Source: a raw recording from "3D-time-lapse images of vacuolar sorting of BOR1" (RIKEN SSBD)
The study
The authors move Arabidopsis seedlings expressing the borate exporter BOR1-GFP from 0.5 to 100 µM boric acid, image the living root epidermis, and ask whether the adaptor complexes AP-3 and AP-4 take part in vacuolar sorting of BOR1.

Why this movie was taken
It is one of a set comparing wild-type controls with ap3 and ap4 subunit mutants. This 4-day-old seedling is ap4m-3, lacking the AP-4 mu subunit. BOR1-GFP is driven by the BOR1 promoter with its 5'UTR, which mediates boron-dependent translational repression. Left: BOR1-GFP, grey. Right: same field, BOR1-GFP green and a membrane and endocytosis dye magenta (FM4-64, inferred from a companion series; staining time unknown). Single confocal plane, 23 °C, 0.268 µm per pixel, each panel 160 µm wide. Transfer is time 0, before the first frame. Nine frames: nominally 3, 15, 30, 45, 60, 75, 90, 105 and 120 min; the 6th and 8th (75, 105 min) are black placeholders. Each time point is a separately refocused, unaligned snapshot, so position, tilt and focal plane can jump and single puncta cannot be followed. GFP settings were constant; red laser power or gain was raised during the series, so magenta brightness is not comparable between frames. Lightly smoothed; no bleach correction.

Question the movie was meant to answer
Where is BOR1-GFP in ap4m-3 root epidermal cells at each time after transfer to 100 µM boric acid, and do its distribution and intensity change?

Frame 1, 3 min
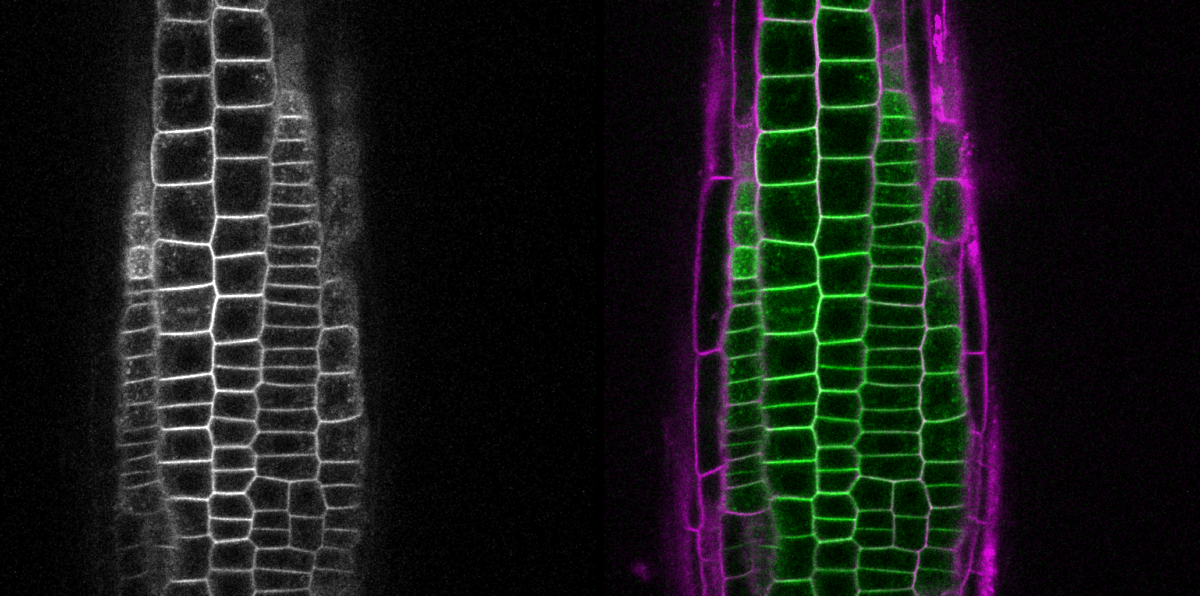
The epidermal cells of this root still hold most of their BOR1 at the plasma membrane, the state expected of a boron-starved root. BOR1 exports borate, and in other work it sits mainly on the stele-facing side of cells, passing scarce boron toward the xylem. Because excess boron is toxic, high boron is known to trigger BOR1 ubiquitination and to send it through the trans-Golgi network/early endosome and multivesicular bodies into the vacuole for degradation. The 5'UTR can also repress new synthesis, but this needs more boron than degradation does [PMC8136889], so how far it acts at 100 µM is uncertain. This experiment asks whether vacuolar sorting needs AP-4, an adaptor that lies with vacuolar-trafficking machinery on one zone of the trans-Golgi network [PMC7997971].

At 3 min, BOR1-GFP outlines cells from the small meristematic ones to the larger ones further shootward, most strongly on transverse faces; each line combines two adjoining membranes. This optical section cannot properly show inner-versus-outer polarity. Sparse, faint cytoplasmic puncta are probably endosomes in ordinary recycling or early uptake, and most cell interiors are dark, with no obvious vacuolar GFP. The outermost cells, probably lateral root cap, take the membrane dye but show little BOR1-GFP. Losing AP-4 mu therefore has not prevented BOR1 from reaching the plasma membrane; whether it alters removal remains to be seen.

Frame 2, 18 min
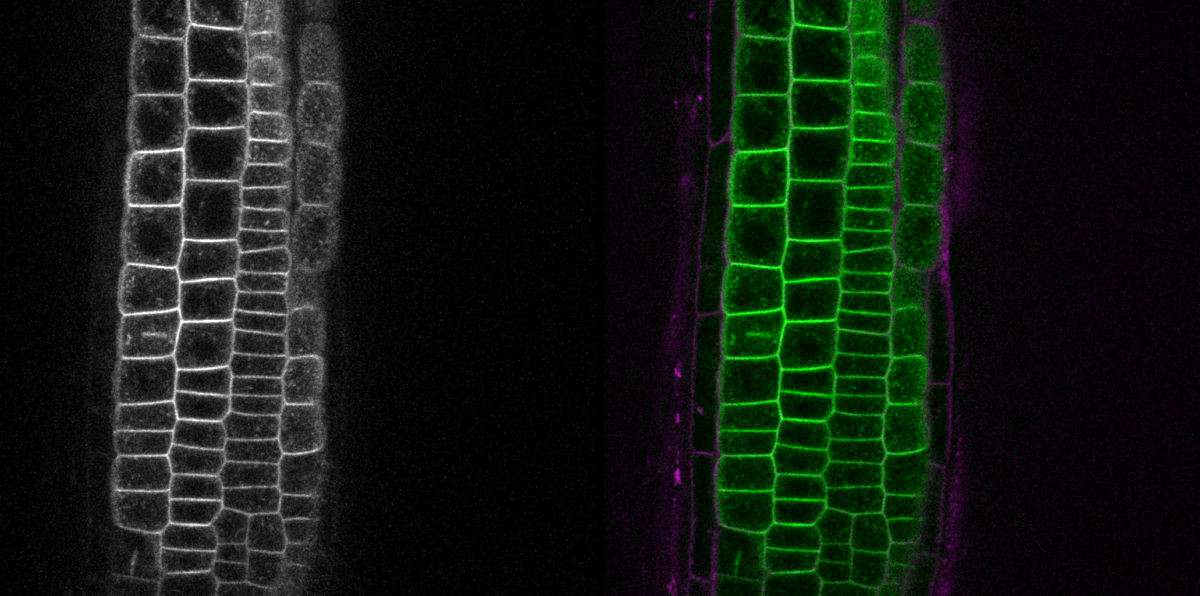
BOR1 stays at the plasma membrane after roughly a quarter of an hour in high boron, and this root shows no measurable removal yet. Typical outlines are as bright as at 3 min, transverse faces remain sharply labelled, and no vacuole fills. Cytoplasmic puncta are not clearly more numerous; the haze in the outer right file is most simply its peripheral cytoplasm coming into the section. Wild-type roots also keep their outlines at this time but already show about one and a half to two times as many BOR1 puncta as at 3 min, so endosomal entry may be starting later in this mutant root. The weaker dye makes BOR1 dominate the overlay without implying more BOR1.

The clearest change is cytokinesis. One cell in the left file, recognizable by its neighbours' wall pattern, held a faint, broken midzone band at 3 min and now has a brighter transverse line, about 6 µm long, that stops short of the side walls. This is a cell plate, probably built by vesicle fusion and receiving BOR1 from newly made or recycled pools. In a BOR1-poor cell at the tipward end of the same flank, a short longitudinal line with at least one free end is probably a second plate, in a cell dividing parallel to the root surface. BOR1 delivery to a forming plate therefore does not strictly require AP-4 mu; its vacuolar sorting remains untested.

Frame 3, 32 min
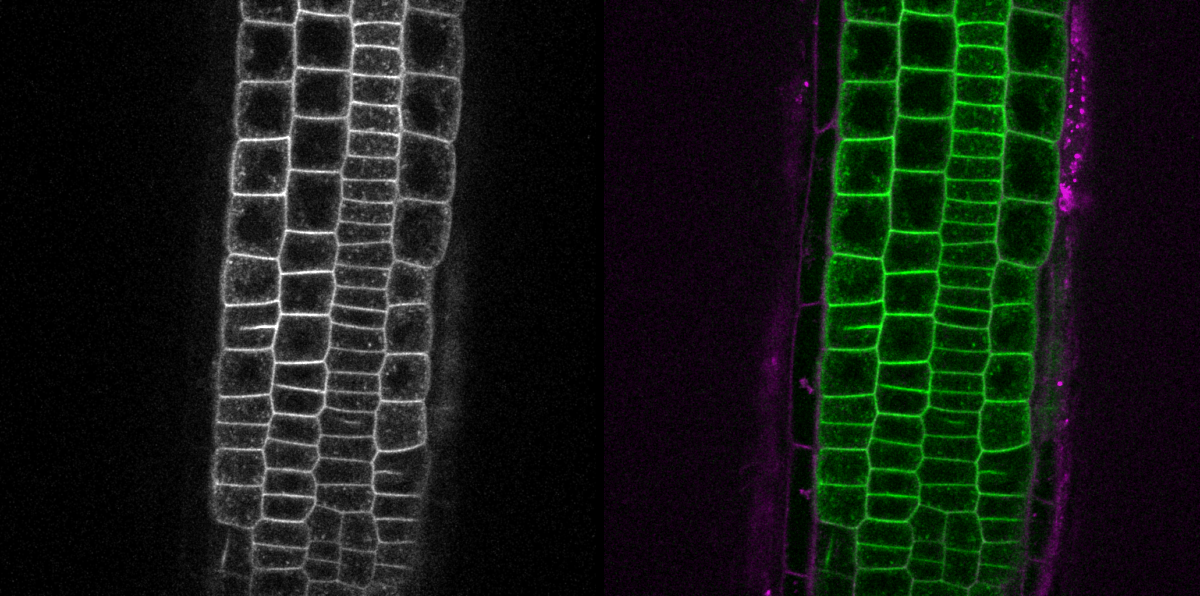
After half an hour in high boron, BOR1 in this root is still almost entirely at the plasma membrane, with only a weak sign of endosomal entry. Puncta are somewhat more frequent in the narrow cell file than at 18 min, but not in the left file and scarcely across the root, so a faster flow into endosomes is not shown. Transverse faces stay bright. Wild-type roots behave differently at this time: their puncta have become two to three times as frequent as at 3 min and their outlines have fallen to about 65-85%. Removal in this ap4m-3 root therefore appears delayed, although each genotype is seen in only a root or two. GFP alone cannot say which endosome the puncta are. Cell centres, occupied by nuclei or vacuoles, remain dark, so bulk vacuolar delivery is not evident.

Cytokinesis continues: the left-file plate has brightened, reached about 13 µm and joined the side wall facing the neighbouring file, while its other edge still ends free. Further plates appear nearer the tip: a short free-ended one in the narrow file, one in the right file attached on its inner side only, and the longitudinal one on the left flank, now longer. Plate growth and BOR1 loading thus continue without AP-4 mu, even as boron is high.

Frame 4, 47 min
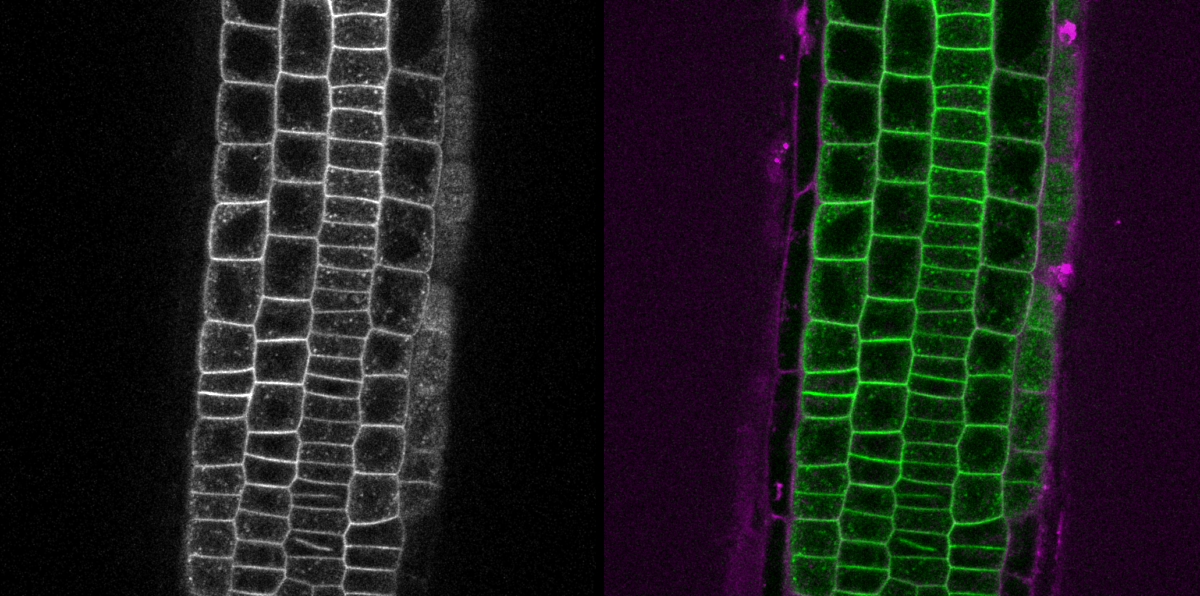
BOR1 still stays mainly at the plasma membrane, while a slow loss may be starting. Transverse walls of the left file are now about a quarter dimmer than at 3 min and those of the neighbouring file about a tenth, though the typical outline across the root is almost unchanged; early loss, tilt or bleaching could all contribute. Distinct puncta dot the peripheral cytoplasm of the larger cells and the narrow file, but are only slightly more frequent than before, so the endosomal pool has grown little. Wild-type roots have lost about half of their outline signal by this time. Dark interiors, including a sharply bounded one in the left file, show no bulk BOR1-GFP accumulation in vacuoles. Faint dye puncta also appear inside cells, suggesting endocytosed membrane, but the raised red signal prevents timing its uptake. The hazy outer right file is probably sectioned through its cortical cytoplasm.

The left-file cell plate has joined the second side wall, separating two daughters, and the right-file plate now spans its cell too. Their clear lines show that BOR1 loading and plate attachment are completed without AP-4 mu. In the narrow file nearer the tip, the plate seen at 32 min has nearly crossed its cell, and a new oblique, free-ended plate has formed in the next cell but one or nearby.

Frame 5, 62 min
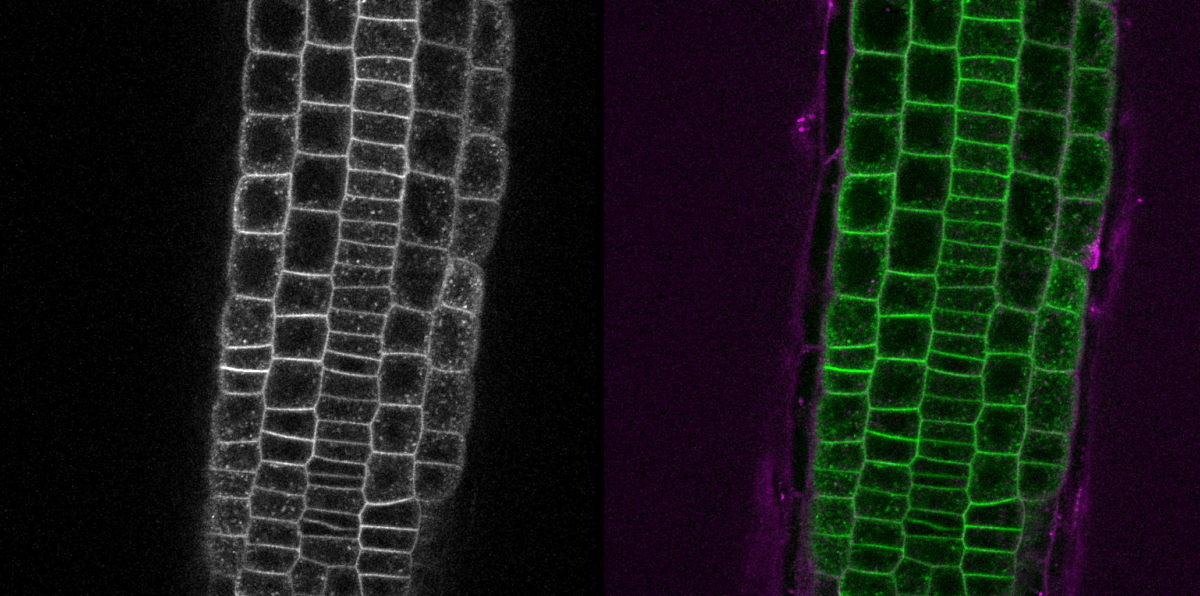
About an hour into high boron, BOR1 in this root is moving gradually from the plasma membrane, probably into endosomes. Puncta are at their most plentiful so far, about one and a half times as frequent as at 3 min, while typical outlines have slipped to about 85% of their starting brightness. Tilt and bleaching could add to the loss. Wild-type roots are well ahead: their outlines are at about 40% and their puncta have already peaked and begun to decline. A beta-subunit mutant, ap4b-2, falls between, at about 56%. Slow removal in two AP-4 mutants suggests that AP-4 helps, directly or indirectly, to clear BOR1. One possibility is that BOR1 left unsorted at the trans-Golgi network recycles to the surface. The outermost right file now shows dark centres and separate puncta, supporting the earlier view that its haze was a cortical section; its puncta are not necessarily new.

No cell interior fills with GFP, but vacuolar proteases and acidity can extinguish GFP, so dark vacuoles do not exclude delivery.

The left-file division wall is still gaining BOR1 and is now brighter than the older walls around it, so young membrane continues to load BOR1 despite high boron. In the narrow file nearer the tip, both recent plates now span their cells, again consistent with AP-4-independent plate growth.

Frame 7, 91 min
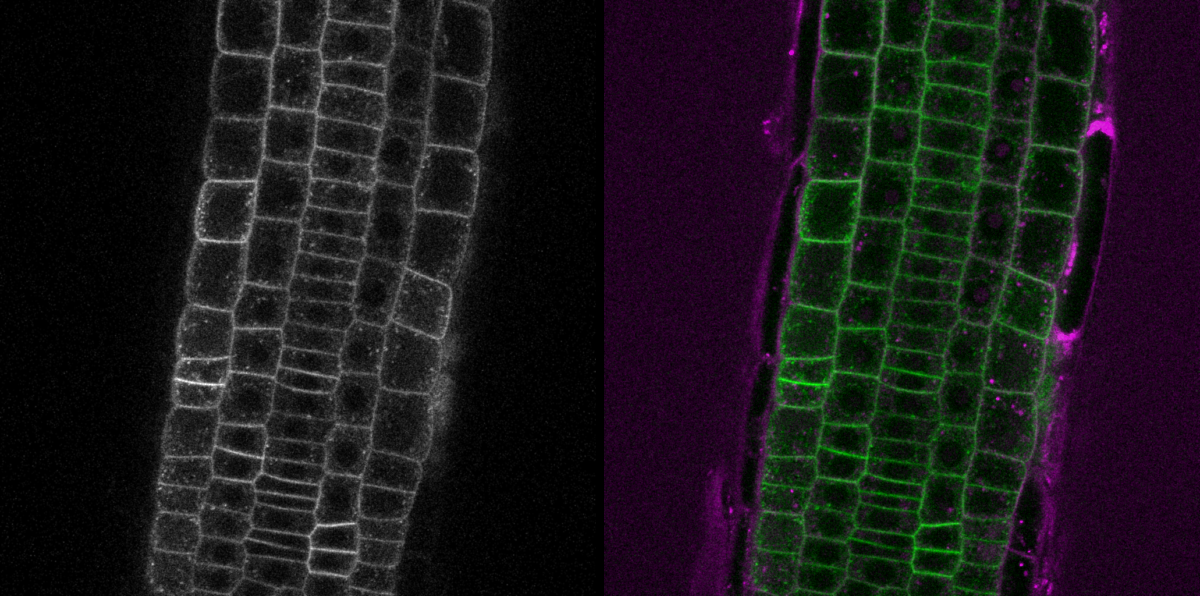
BOR1 is now being lost from much of the plasma membrane in this root. With GFP settings unchanged, typical outlines are at about half their 3-min brightness, down from about 85% at 62 min, including transverse faces that had been strong. Endocytosis and degradation would explain this, with bleaching and a new focal plane contributing an unknown share. Loss is far from complete: one large left-file cell and the left-file division wall still stand out, but both were already BOR1-rich, so they need not be resisting removal.

BOR1 puncta persist but are now dimmer and roughly half as frequent as at 62 min, and some lie inside both left-file daughters. The endosomal pool is thus shrinking along with its source, with no obvious build-up in enlarged compartments. Dark, rounded centres in the inner right file, probably nuclei, remain free of GFP, and no vacuole fills.

Larger dye puncta now lie inside many cells, often without matching BOR1, consistent with membrane uptake into other endosomal compartments, though the raised red signal exaggerates the change. BOR1 removal is therefore possible without AP-4 mu, but late: wild-type roots keep only about 22% of their outline signal at this time and ap4b-2 about 39%. Bleaching would dim all of them, so it does not readily explain the slower mutant loss.

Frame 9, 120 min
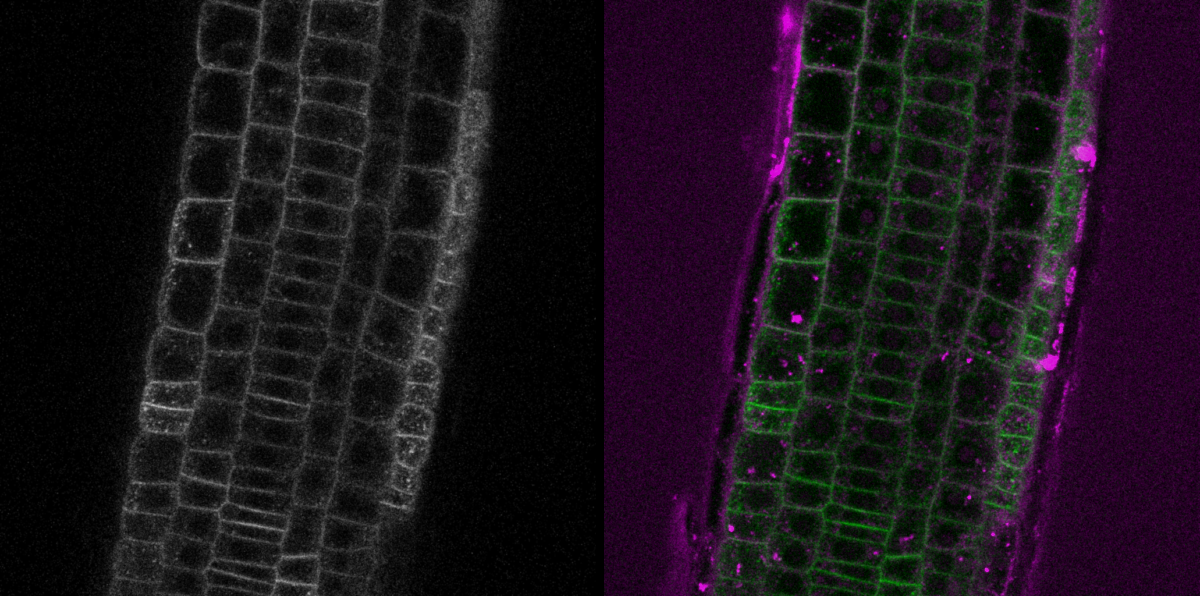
By two hours in high boron, this root has lost still more BOR1 from the plasma membrane. Typical outlines are at about a third of their 3-min brightness, and the BOR1-rich large left-file cell has dimmed too. Continued endocytosis and degradation would do this, with bleaching and the deeper or tilted section contributing. Removal remains incomplete: wild-type roots keep only about 14% and ap4b-2 about 24%. The left-file division wall has also dimmed, to about half its 62-min brightness, yet still stands out above its neighbours. Nearer the tip, the two plates built in the narrow file earlier in the series are now brighter than the older walls beside them, and the first of them is brighter than at 62 min. Young membrane thus appears to have kept gaining or retaining BOR1 while older membrane lost it.

A neighbouring file, newly in view along the right flank, shows abundant BOR1 puncta and bright cross-walls. The section grazes its cortical cytoplasm, so this shows BOR1 persisting there rather than a fresh burst of uptake.

Dye-positive bodies up to about 2 µm across mostly lack matching BOR1, and the big vacuole-like interiors stay dark, though GFP quenching could hide delivery. The series fits slowed BOR1 removal without AP-4 mu, with BOR1 held longer at the plasma membrane rather than piled up in endosomes. The blocked step and vacuolar arrival remain unproven.

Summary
Root epidermal cells short of boron keep the borate exporter BOR1 at the plasma membrane. In other work, high boron triggers its ubiquitination, endocytosis and vacuolar degradation; 5'UTR-dependent repression of synthesis needs still more boron [PMC8136889]. In this ap4m-3 root, BOR1-GFP outlined cells at 3 min, most strongly on transverse faces, with only sparse puncta. Typical outlines stayed near their starting brightness through 47 min, then fell to about 85% at 62 min, half at 91 min and a third at 120 min. Puncta rose only modestly, peaked at 62 min, then became fewer and dimmer without build-up in enlarged compartments, and no vacuole visibly filled with GFP. Two wild-type roots lost outline signal much sooner, to about half at 47 min and 14% at 120 min, and their puncta peaked near 32 min. Removal is thus possible without AP-4 mu but appears slower. Meanwhile several cells divided: a left-file midzone band at 3 min became a free-ended plate at 18 min, joined one side wall by 32 min and both by 47 min, and further plates formed nearer the tip. BOR1 delivery to the plasma membrane and cell plate therefore does not strictly require AP-4 mu.

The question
The movie answers well for where BOR1-GFP is, and with its controls suggests a delay. BOR1-GFP is mainly at the plasma membrane at 3–47 min, with puncta clearest at 62 min; at 91 and 120 min outlines are much weaker yet still present. Distribution and intensity therefore do change, but about 30 min or more behind wild type. The ap4b-2 root is also slow (about 56% at 62 min and 24% at 120 min), whereas an AP-3 mutant, ap3m-1, follows wild type. The delay looks like BOR1 persisting at the plasma membrane rather than in endosomes, so slower uptake or more recycling are both possible. Bleaching adds an unknown share to the dimming but does not readily explain the difference from wild type. The brightest lines at 3 min reach the display limit, so early loss may be underestimated. The 3, 47, 62 and 120 min frames show this best; 75 and 105 min are missing. Vacuolar arrival is not shown, because dark vacuoles could mean no delivery or quenched, degraded GFP. One root per allele and two wild-type roots cannot measure the effect firmly; replicate roots and a bleaching control are needed.

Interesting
1. Young division walls stay bright while older walls fade. The left-file wall gains BOR1 until 62 min, then falls by about half by 120 min, so it is not immune to loss; a narrow-file plate brightens between 62 and 120 min as its neighbours dim. New membrane may receive more BOR1 or internalize it more slowly. The brightness is clear, the cause uncertain. Photoconvertible BOR1 with a cytokinesis marker, in wild type and mutant, would separate delivery from retention.

2. The left-file plate meets one side wall before the other (32, then 47 min), suggesting asymmetric plate expansion, and a right-file plate at 32 min is likewise attached on one side only. I am fairly confident for this plane, but tilt could mislead. Time-lapse z-stacks with a phragmoplast marker, across many divisions and in wild type, would show whether it is usual.

3. Dye-positive bodies at 91–120 min mostly lack matching BOR1. BOR1 and bulk membrane may part during trafficking, or GFP may be lost there first; raised red signal, fading GFP and unknown staining time limit confidence. Timed FM4-64 pulses with TGN, multivesicular-body and tonoplast markers, plus vacuolar ATPase or protease inhibition, would test this.

